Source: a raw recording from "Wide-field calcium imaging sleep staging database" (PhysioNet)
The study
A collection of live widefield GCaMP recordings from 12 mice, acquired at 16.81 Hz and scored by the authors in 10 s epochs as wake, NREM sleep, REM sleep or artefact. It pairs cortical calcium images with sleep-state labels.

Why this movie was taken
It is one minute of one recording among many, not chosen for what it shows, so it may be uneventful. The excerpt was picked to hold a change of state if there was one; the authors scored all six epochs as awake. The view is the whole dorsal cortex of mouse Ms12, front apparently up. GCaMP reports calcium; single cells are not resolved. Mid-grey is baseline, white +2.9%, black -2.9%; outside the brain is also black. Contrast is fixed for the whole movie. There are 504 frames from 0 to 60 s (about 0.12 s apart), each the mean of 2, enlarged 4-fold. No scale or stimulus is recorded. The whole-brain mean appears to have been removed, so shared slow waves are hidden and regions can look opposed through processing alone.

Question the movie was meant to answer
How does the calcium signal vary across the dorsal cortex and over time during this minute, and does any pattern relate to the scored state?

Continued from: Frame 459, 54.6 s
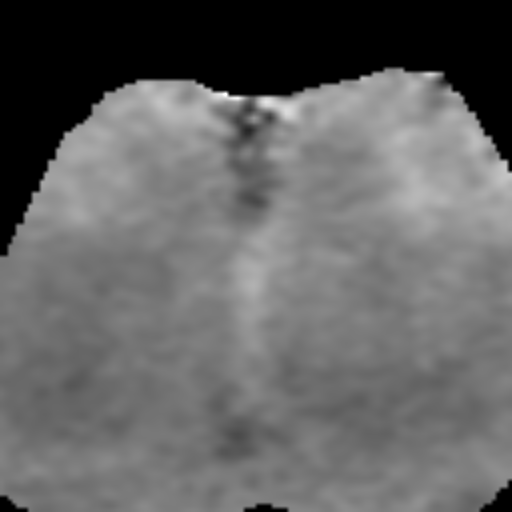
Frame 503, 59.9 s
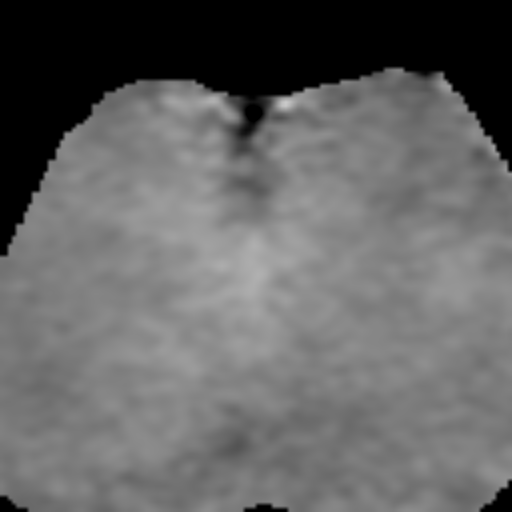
The anterolateral cortex, probably motor and face areas, continues to be recruited in short bouts rather than one sustained volley, perhaps as the awake mouse whisks or licks intermittently. The paired rise of 54.6 s is gone by 55.5 s. Posterolateral cortex rises briefly on both sides near 56.1 s, a right lateral patch appears at 56.4 s, and anterolateral cortex reaches about 0.5% on both sides at 57.3-57.7 s. The cortex is nearly even at 59.0 s, then a third anterolateral rise of similar size comes at 59.3-59.4 s and reverses within 0.3 s. Pairing suggests shared callosal or thalamic drive.

By 59.9 s medial central cortex rises faintly on both sides of the midline. This haze is wider than the sinus, so medial motor or limb neurons may contribute, although mean removal could exaggerate it. The midline line almost vanishes from 59.0 s through the last anterolateral bout and then returns, as subtracting a shared rise could make it do, while the frontal segment and posterior patch stay dark. The frontal tip breaks into stripes and re-forms, as tissue movement would.

These brief, shifting patterns fit wakefulness, but with no other state within this minute they cannot identify a wake-specific signature.

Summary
Cortical neurons take up calcium when they fire, so GCaMP reports pooled local activity. Callosal and shared thalamic connections normally link matching areas of the two hemispheres. For the first 20 s sensorimotor areas rise in short, mostly paired bouts of about 0.5%: anterolateral, probably motor and face, cortex at 3.8 and 5.2-5.6 s, and central, probably limb and trunk, cortex at 7.6, 13.6 and 17.5-19.3 s. From about 20.6 s one large event dominates. The frontal midline and posterior edge brighten in at least four surges by 22.9 s and a weaker one at 24.6 s, while anterolateral cortex falls by about 1%. A slow aftermath follows. Central cortex sinks on both sides to about -1.1% near 30 s and recovers by about 40 s; the sinus line goes from -1.6% to about +1%; the frontal midline and posterior patch drift from strongly positive to about -1%. Short anterolateral bouts continue on both sides (48.1, 54.6, 57.3, 59.4 s). Movement may drive these changes, but no behaviour was recorded here. The frontal tip flips sign about three times a second for much of the minute, probably through tissue or vessel movement.

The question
The movie answers this partly. The signal varies on two scales: brief paired bouts of areas, lasting under a second to about 2 s, and a single event whose after-effects last about 20 s or more. The largest changes lie along the midline and edges (21.2, 31.7 s), where displacement or blood may contribute. It cannot relate a pattern to state, because all six epochs were scored awake. In a minute from another mouse, half NREM and half awake, the size of fast fluctuations and the left-right matching did not clearly separate the halves. Mean removal hides shared slow waves and can exaggerate opposition between areas, so the images alone do not exclude NREM sleep.

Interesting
1. The frontal midline and posterior edge surge together from 20.6 s while frontal cortex falls. Two other awake minutes of this mouse show closely similar events, so this is a repeatable response, perhaps to a body movement that shifts the brain and sinuses; medial frontal and retrosplenial firing may add to it. I am moderately confident that movement contributes, less so that it explains everything. Body video, abdominal EMG and imaging of calcium-insensitive GFP would separate these.

2. Central cortex stays low on both sides for about 15 s after the event, deeper at first on the right, and the other two minutes show a similar, shallower low. Running raises blood volume in limb cortex but not frontal cortex (PMC6893036), so extra blood dimming GCaMP fits the place and pace; reduced firing is the alternative. Confidence is moderate that it follows the event, low on its cause, because this type of recording is often corrected for haemoglobin (PMC5648115). Simultaneous haemoglobin maps with the mean restored, and bilateral electrodes, would test it.

3. The sinus line turns from dark to bright over about 15 s, while the frontal midline and posterior patch drift together the other way until about 47 s. Slow changes in venous blood, or slow return of displaced tissue, could do this; sinus blood can cast shadows on fluorescence near it (PMC12119086). Confidence is low to moderate. Reflectance imaging of haemoglobin and retrosplenial recordings would distinguish them.

